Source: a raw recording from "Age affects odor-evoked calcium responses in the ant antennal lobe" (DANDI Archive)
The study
The authors image odour responses in the antennal lobe of living clonal raider ants (Ooceraea biroi) and compare ants about two weeks and about two months old. Ants receive one of five general odorants, two alarm pheromones or paraffin oil solvent; odorants are used at 3% or 48%.

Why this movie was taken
It is one trial of many in that comparison, not chosen for what it shows. A 15-day-old worker (clonal line B; ie1-DsRed, ObirOrco-QF2, 15xQUAS-GCaMP6s) receives 3% isopropanol, triggered from 2.4 to 7.4 s. GCaMP6s reports calcium in Orco-positive olfactory sensory axons in the glomeruli. Two-photon, right lobe; up is lateral, right anterior. Top: mean of 4 planes 25-70 µm deep; bottom: 4 planes 85-130 µm deep. Left: fluorescence; right: dF/F against the first 3 volumes (dark grey none, brighter a rise, black a fall). 40 volumes, 1.21 s apart, 0 to 47.18 s; 0.385 µm per pixel. Only 8 of 33 planes are used, so glomeruli elsewhere are missed. Planes are aligned in x and y only; depth shifts can cause flicker or mottling, and bleaching slow dimming, neither corrected. Rows have separate fluorescence contrast.

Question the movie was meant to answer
Does calcium in the glomeruli of this young ant change around the isopropanol stimulus, and if so where and when?

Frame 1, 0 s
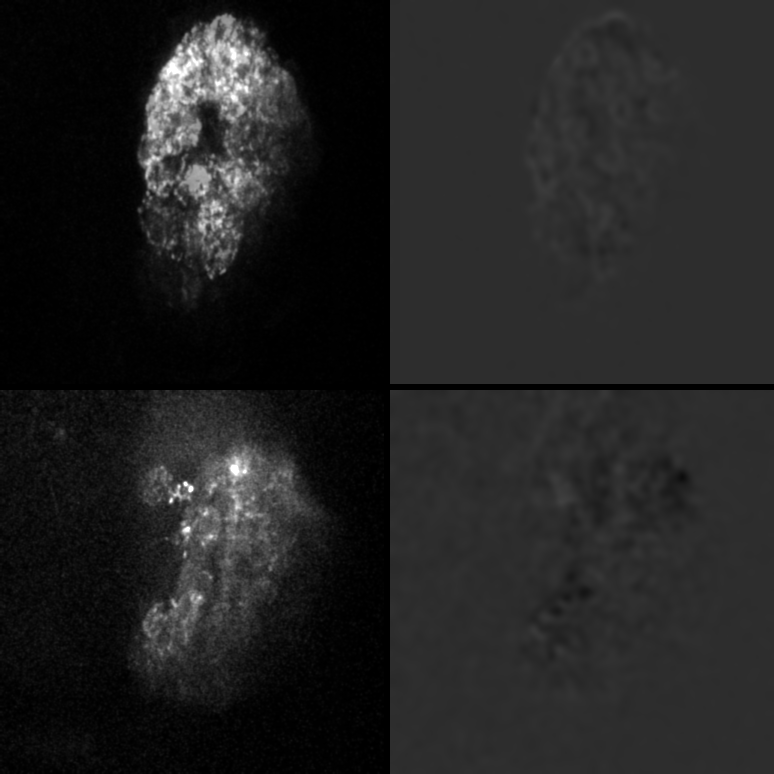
The olfactory sensory axons are at rest in this frame, about 2.4 s before the isopropanol trigger. Their cell bodies lie in the antenna. Each axon carries odour information into the antennal lobe, where axons expressing the same odorant receptor generally converge on one glomerulus and synapse onto projection neurons and local interneurons. Orco is the shared co-receptor that forms the odour-gated channel with each tuned receptor. Odour binding depolarises the neuron, spikes reach the terminals, and calcium enters there, which GCaMP6s reports as brighter fluorescence. Only the sensory input is labelled, so the downstream neurons are invisible.

In the shallow planes, densely packed terminals fill an oval of tightly apposed glomeruli around an unlabelled gap, probably a space lacking Orco-positive axons. Deeper, the labelling is patchier: terminals outline several rounded glomeruli along the posterior-medial and medial-posterior side, with a few intense puncta. This resting fluorescence shows where indicator-filled axons are, not which are firing.

The shallow dF/F is almost flat. The small dark patches deeper are not convincing inhibition, since this volume belongs to its own baseline and slight depth shifts could produce them. The test is whether 3% isopropanol recruits a few glomeruli, many, or none.

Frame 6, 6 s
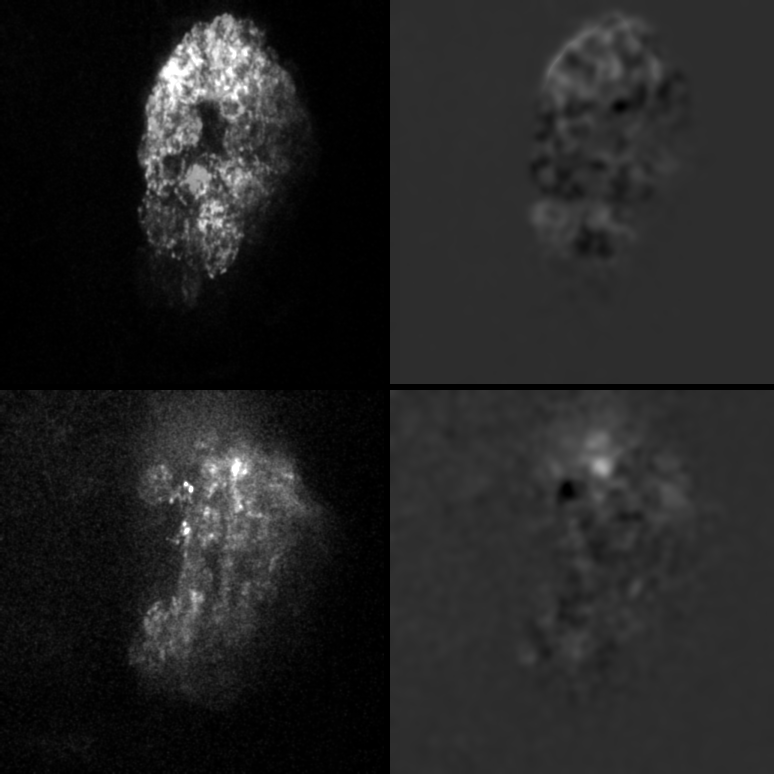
A small group of sensory terminals in the deep lateral lobe has probably begun to respond to isopropanol. The patch shows little change at about 3.6 s, rises by about 40% at 4.8 s and 55% by 6 s, with a fainter rise just lateral to it. Odour travel, receptor activation and GCaMP6s rise time could together explain the lag of about two seconds after the trigger. Calcium entering with each arriving spike would then build up while odour remains.

In the shallow planes, the lateral cap and a posterior-medial glomerulus also brighten, each by little more than 10%. In a second isopropanol trial on this ant, the same three places brighten at 5-6 s, whereas a propionic acid trial shows no such rise, so chance movement is a weaker explanation.

Caution is still needed. Puncta posterior and medial to the deep patch have dimmed slightly, which suggests some displacement, though that dimming began before the odour. The lateral shallow rise partly follows the lobe's edge, and similar mottling preceded the trigger. Most sampled glomeruli show no clear response. Decay after odour offset would favour a real response.

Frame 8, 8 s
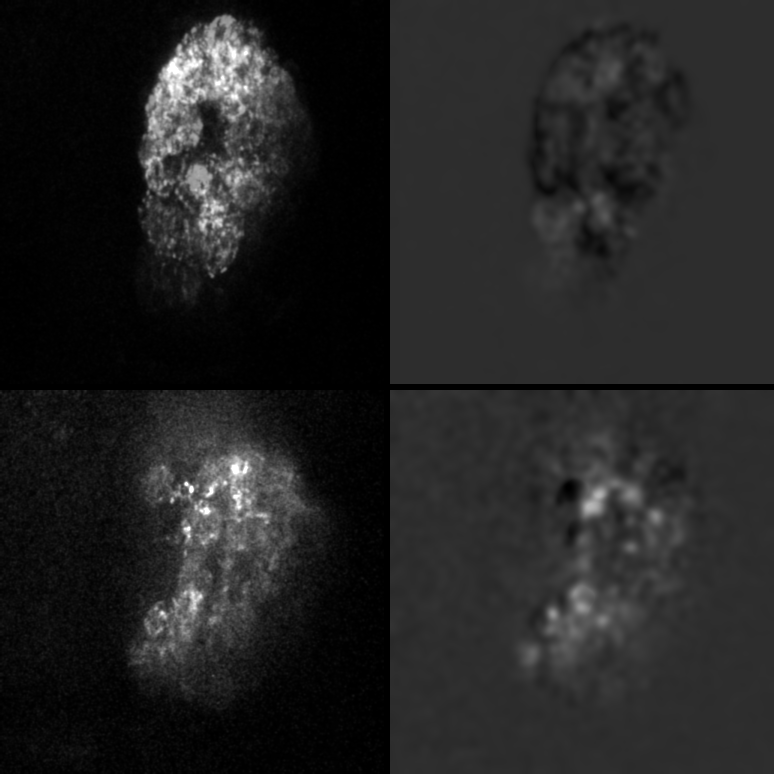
A second and larger set of deep sensory terminals brightens as the odour ends, probably in part because isopropanol has driven calcium into them. Between about 7.3 and 8.5 s the lateral arc, medial to the earlier patch, climbs from under 20% to 60%; the compact posterior-medial spot rises to about 40%, and the diffuse posterior-medial area and an anterior glomerulus to 20-25%. In a second isopropanol trial on this ant, the same places brighten between about 7 and 11 s; a propionic acid trial with the same timing shows nothing similar, so valve switching or airflow alone is unlikely to be the cause. In flies, the pattern across sensory axons also changes at odour offset, and some glomeruli respond mainly then [PMC5960692].

Some displacement is mixed in. Deep puncta change, and one posterior-medial glomerulus gains a sharper outline, so an odour-triggered movement could contribute. The shallow glomeruli keep their structure over this volume, however, which argues against a large shift of the whole lobe.

The first lateral patch has fallen to under a third of its peak and the shallow lateral cap is nearly back to baseline, as expected if their terminals were adapting or clearing calcium. A smooth decay of the new rises without changing structure would support calcium; abrupt switching would favour motion.

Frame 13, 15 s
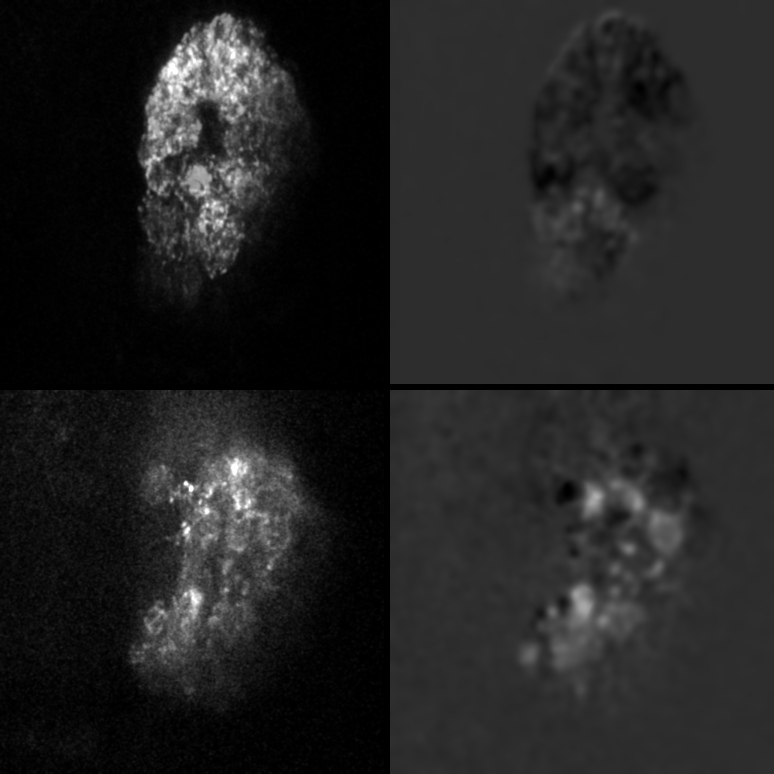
The deep sensory terminals that brightened around odour offset are still bright about 7 s later, as a slowly decaying isopropanol response would be. The lateral arc peaks near 70% at about 10 s and is down to 50% by 15 s; the posterior-medial spot peaks slightly later and also declines, while the fine structure in both places changes little. GCaMP6s signal usually falls within a few seconds once firing stops, so this would require lingering odour or prolonged firing. Slow returns over several seconds, and occasional peaks after offset, are known from projection neurons in carpenter ants [PMC2841603].

One anterior glomerulus strengthens from a faint ring at about 10 s to a filled disc by 13-15 s, rising to about 30%. It too brightens in the second isopropanol trial on this ant. The fluorescence also resolves rounded outlines there and in its neighbours, so terminals sliding into the planes may add to a late response.

The shallow lobe behaves differently. At 12-13 s its rises and falls become more mottled, including a brief rise in the medial tip, and by 15 s its structure is nearly restored. Its average barely changes, so this is better read as transient movement than inhibition. The deep rises do not follow that excursion, which separates them from it.

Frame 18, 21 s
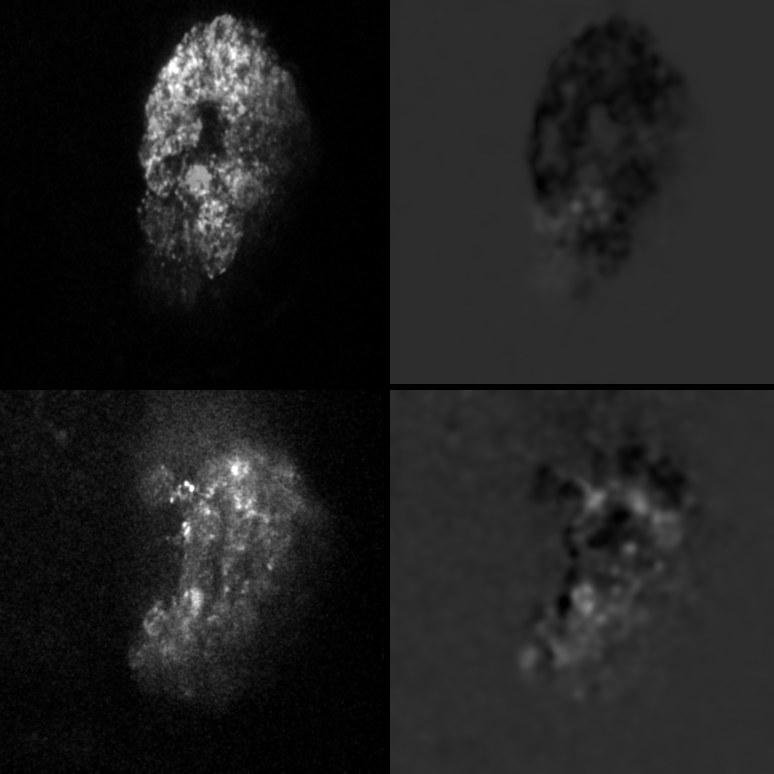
The deep terminals that brightened near odour offset continue to fade together between 15 and 21 s, which fits sensory axons slowly clearing calcium as their firing subsides. The lateral arc falls from about 50 to 25%, the posterior-medial spot from nearly 60 to 30%, and the diffuse posterior-medial rise halves. Fine structure in the arc and posterior-medial lobe is largely preserved meanwhile, so the smooth-decay test proposed at 8 s leans toward calcium, although bleaching also contributes to the decline. No new population joins in.

The anterior glomerulus also dims, its filled disc thinning to a faint, partly ring-like patch. Here the outlines blur as well, so clearance and drift out of the sampled depth cannot be separated.

The shallow lobe's fall becomes broader and more even by 21 s, averaging about 10%, just when its glomeruli look most like they did at the start. With the anatomy nearly back in register, bleaching is the simplest cause; reduced resting calcium cannot be excluded, but nothing ties it to particular glomeruli. A posterior-medial shallow glomerulus, raised since about 6 s, stays slightly above baseline while the rest dims, which again fits a slow response.

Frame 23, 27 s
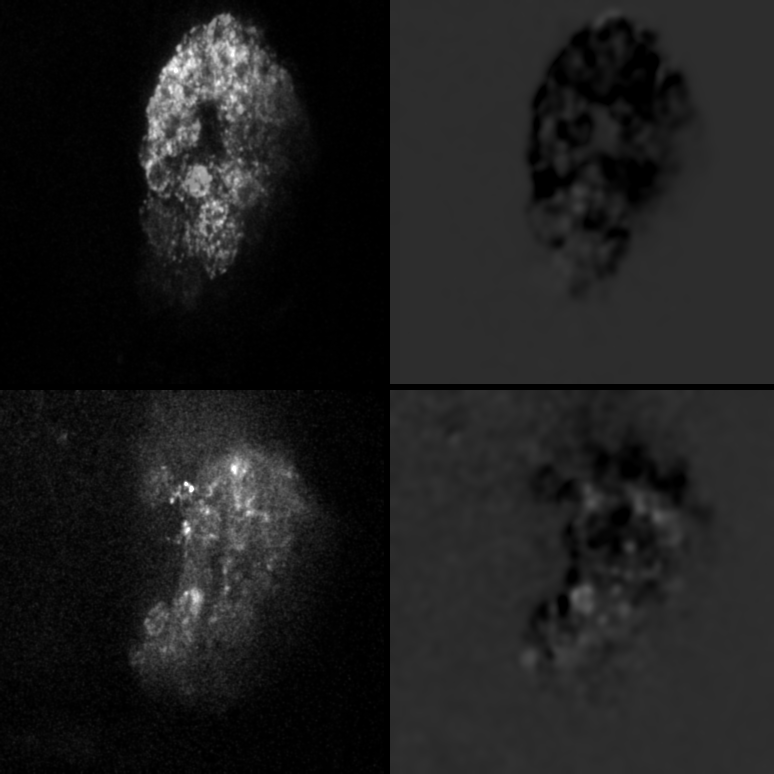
The deep sensory terminals have almost finished their long fade, and no new odour-linked calcium change appears. The posterior-medial spot rebounds slightly at about 22-23 s, then falls from about 45 to under 15% by 27 s; the lateral arc stays in place but drops to around 10%, and the anterior glomerulus to a little less. A small rebound some 15 s after nominal odour offset could be spontaneous firing or a slight shift, but it interrupts rather than cancels a decline that began near 10 s. Bleaching probably adds to that decline.

The shallow lobe changes separately. Its fall holds nearly level to about 25 s, then deepens within one volume by 27 s, as its fine structure also departs from what it was. Bleaching is too gradual to do this, and calcium clearance would not be expected to darken so many glomeruli so abruptly. At 27 s several medial glomeruli also show crisper rims and darker centres in fluorescence, as expected if the planes now cut them at another depth. Slow bleaching lies beneath, but jumps like this one hide its size.

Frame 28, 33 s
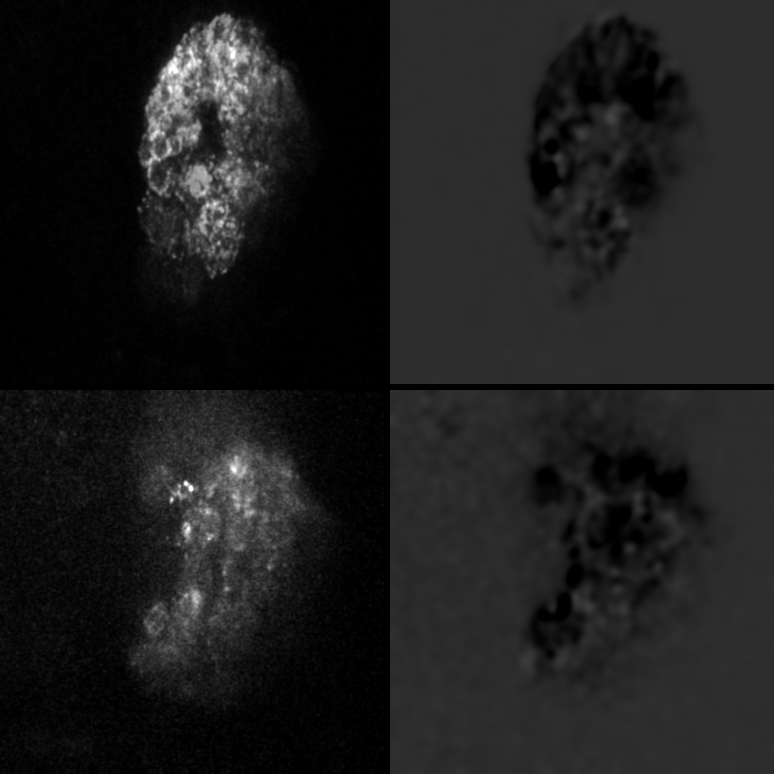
The late sensory signal is now nearly gone, and the shallow lobe probably shifts slightly in depth between about 31 and 33 s. The posterior-medial spot in the deep lobe, still about 13% above baseline at 31 s, falls almost to baseline within one volume, while the lateral arc, already close to baseline, weakens a little more. In fluorescence, the glomerulus at the spot looks rounder and another, more lateral along the posterior side, gains a ring-like outline, so this last step probably includes movement. It comes at the end of a fade lasting some 20 s, however, and one small step more than 25 s after nominal odour offset does not decide what caused the earlier rise.

The shallow fall, deepest at 27 s, eases by a few percent at 30-31 s, which bleaching cannot do. By 33 s it is patchy again, with paired dark and bright edges where posterior glomeruli show crisp new rims. Such pairing fits displaced terminals better than inhibition, though an underlying loss from bleaching remains likely.

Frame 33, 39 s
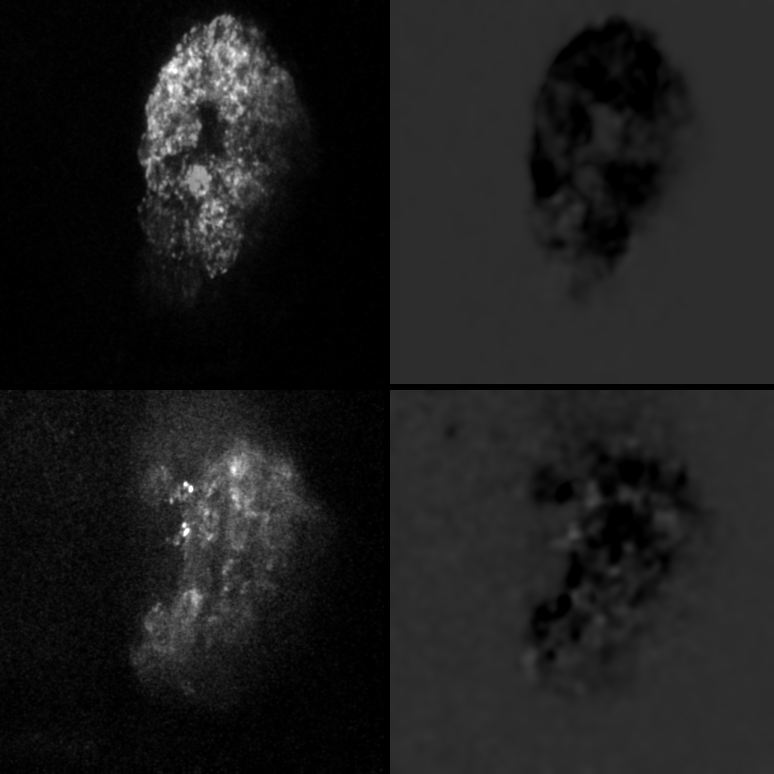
The sensory axons show no new calcium change that can be tied to isopropanol, now some 25-32 s after nominal odour offset; slow drift of the brain and bleaching probably dominate. In the shallow lobe, the crisp rims of the posterior glomeruli at 33 s gradually blur, and the fall spreads again over the lateral cap and into the medial tip, reaching about 20% in both. The compact, densely labelled glomerulus near the unlabelled gap stays evenly bright and close to baseline, but its unnaturally flat interior suggests detector saturation. It therefore cannot show whether its axons changed their calcium, or whether bleaching spared them.

In the deep lobe, the posterior-medial spot partly returns at about 34 s, then fades, so the step at 33 s was a fluctuation rather than a lasting loss. By 39 s, a faint rise appears beside the posterior-edge puncta as those puncta sharpen, probably because their terminals moved into the sampled planes. Spontaneous firing remains possible, but a single volume cannot show it. The persistent dark core farther anterior is not evidence of inhibition.

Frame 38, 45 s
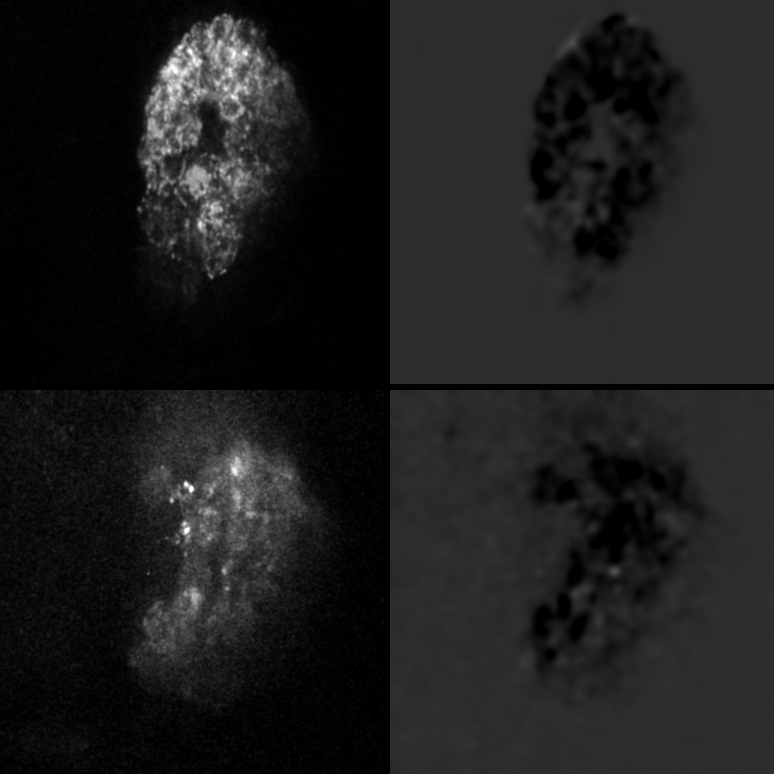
The brain is probably moving back and forth in depth, with no sign that the sensory axons are responding to isopropanol some 32-38 s after nominal odour offset. Shallow glomeruli gain crisp rims and darker centres at about 41 s, blur at 42-44 s and sharpen again by 45 s, including one ring just anterior-lateral to the unlabelled gap. The fall turns from smooth to mottled and back in step with them. In honeybees and some other insects, sensory terminals concentrate at the glomerular rim, so a plane through the middle would show a ring; inhibition would not redraw this anatomy.

In the deep lobe, the rise beside the posterior-edge puncta lasts until 41 s, then fades. A much smaller spot in mid-lobe brightens by 44-45 s over a single punctum, too small to represent a whole glomerulus. The deep lateral fall broadens, so bleaching probably still contributes. Weak or unsampled responses remain possible.

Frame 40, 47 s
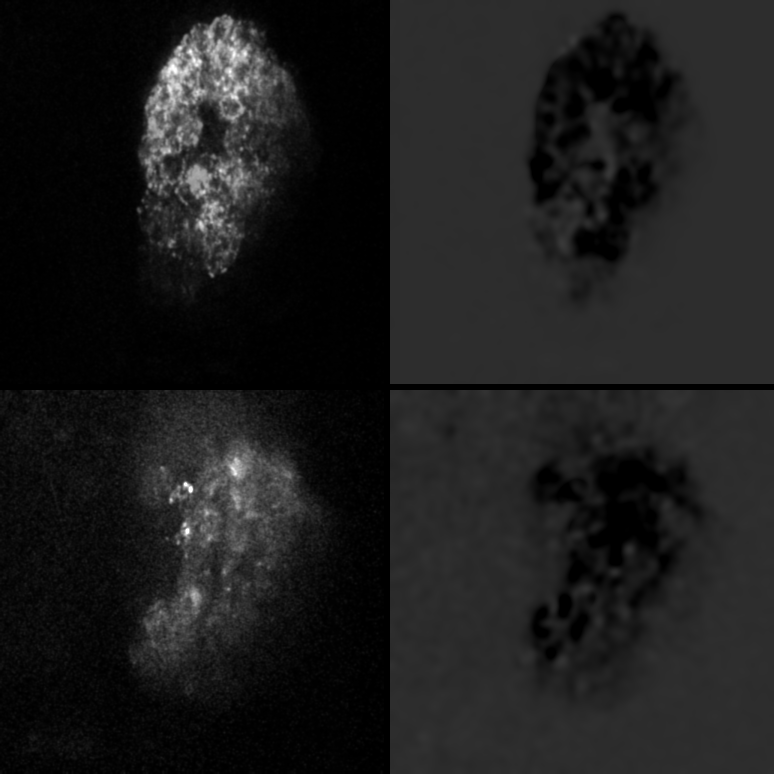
The sensory axons end the recording with no new calcium change, nearly 40 s after nominal odour offset. The mid-lobe spot in the deep planes largely fades by 46 s. A faint rise then appears beside the posterior-edge puncta and is nearly gone one volume later, as those puncta change shape; small movements of labelled terminals through the planes probably explain both. The deep lateral fall spreads a little further, while the shallow fall smooths at 46 s and turns mottled again at 47 s, so bleaching and continued drift probably overlap.

Over the whole trial, two rises have plausible stimulus timing: an early one in the deep lateral patch, shallow lateral cap and a shallow posterior-medial glomerulus from about 5 s, and a later one in the deep arc, posterior-medial and anterior terminals from about 8 s that faded over some 20 s. Both recur in a second isopropanol trial on this ant and neither appears with propionic acid, so probable odour-driven calcium entry is the better reading. Deep anatomy also shifted, however, so displacement accounts for part of it. Responses in unsampled planes would be missed.

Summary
Olfactory sensory neurons in the antenna send Orco-positive axons into the antennal lobe. Axons sharing a receptor generally converge on one glomerulus, where odour-evoked spikes admit calcium that GCaMP6s reports. At 0 s the terminals filled the shallow lobe around an unlabelled gap and outlined several deeper glomeruli.

During the odour, at 4.8-6 s, a deep lateral patch of terminals brightened by up to 55%, and the shallow lateral cap and a shallow posterior-medial glomerulus by just over 10%. Around odour offset, from 7.3 to about 10 s, a deep lateral arc and posterior-medial spot rose to nearly 70%, with weaker rises in the surrounding posterior-medial area and an anterior glomerulus. These faded together over some 20 s, while deep outlines and puncta also changed.

The shallow signal fell unevenly by about 16%, with jumps at 12-13 and 27 s and rings that sharpened and blurred at 41-47 s. Probable odour-driven calcium entry, movement in depth and bleaching overlap in this trial.

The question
Probably yes, with reservations. Calcium probably rose first at about 5 s in the deep lateral patch and a few shallow places, then from about 8 s in the deep arc, posterior-medial and anterior terminals, and lasted to roughly 25-30 s. A second isopropanol trial on this ant repeats both phases at the same places and similar times; its propionic acid trial shows neither. The shallow glomeruli kept their structure as the deep rise began, and the rise did not follow the shallow jumps.

The movie alone does not prove calcium. Deep anatomy changed at the same moment and did not fully return, so an odour-triggered movement could contribute. No solvent trial was compared, and two other young ants given isopropanol moved or drifted too much to confirm the sequence. No convincing inhibition appears, and responses in unsampled planes would be missed. One trial cannot address age.

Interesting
1. The largest rise began near odour offset, in different terminals from the earlier one, and outlasted the odour by many seconds. In flies, the sensory-axon pattern also changes at offset, with some glomeruli responding then or staying active [PMC5960692]. Lingering isopropanol, prolonged firing or an odour-triggered movement could each contribute. I am moderately confident it is odour-linked, less that it is all calcium. Repeated isopropanol and paraffin-oil trials, measured odour delivery and a calcium-insensitive axon label would test it.

2. Several shallow glomeruli showed labelled rims and darker centres at 27 and 41-47 s. Sensory terminals may concentrate in the outer glomerulus, leaving a core for other neurites, as in honeybees [PMC4148592]. I am moderately confident of the rings, less of their cause. High-resolution stacks with synaptic and projection-neuron labels would test this.

3. One compact glomerulus beside the gap stayed evenly bright while its neighbours dimmed. Its interior is far flatter than other bright tissue and its level hardly changes, so detector saturation is the likely reason. It may still receive unusually dense axons or express more indicator, but any calcium change there would be hidden. Imaging at lower laser power and comparing several ants would help.

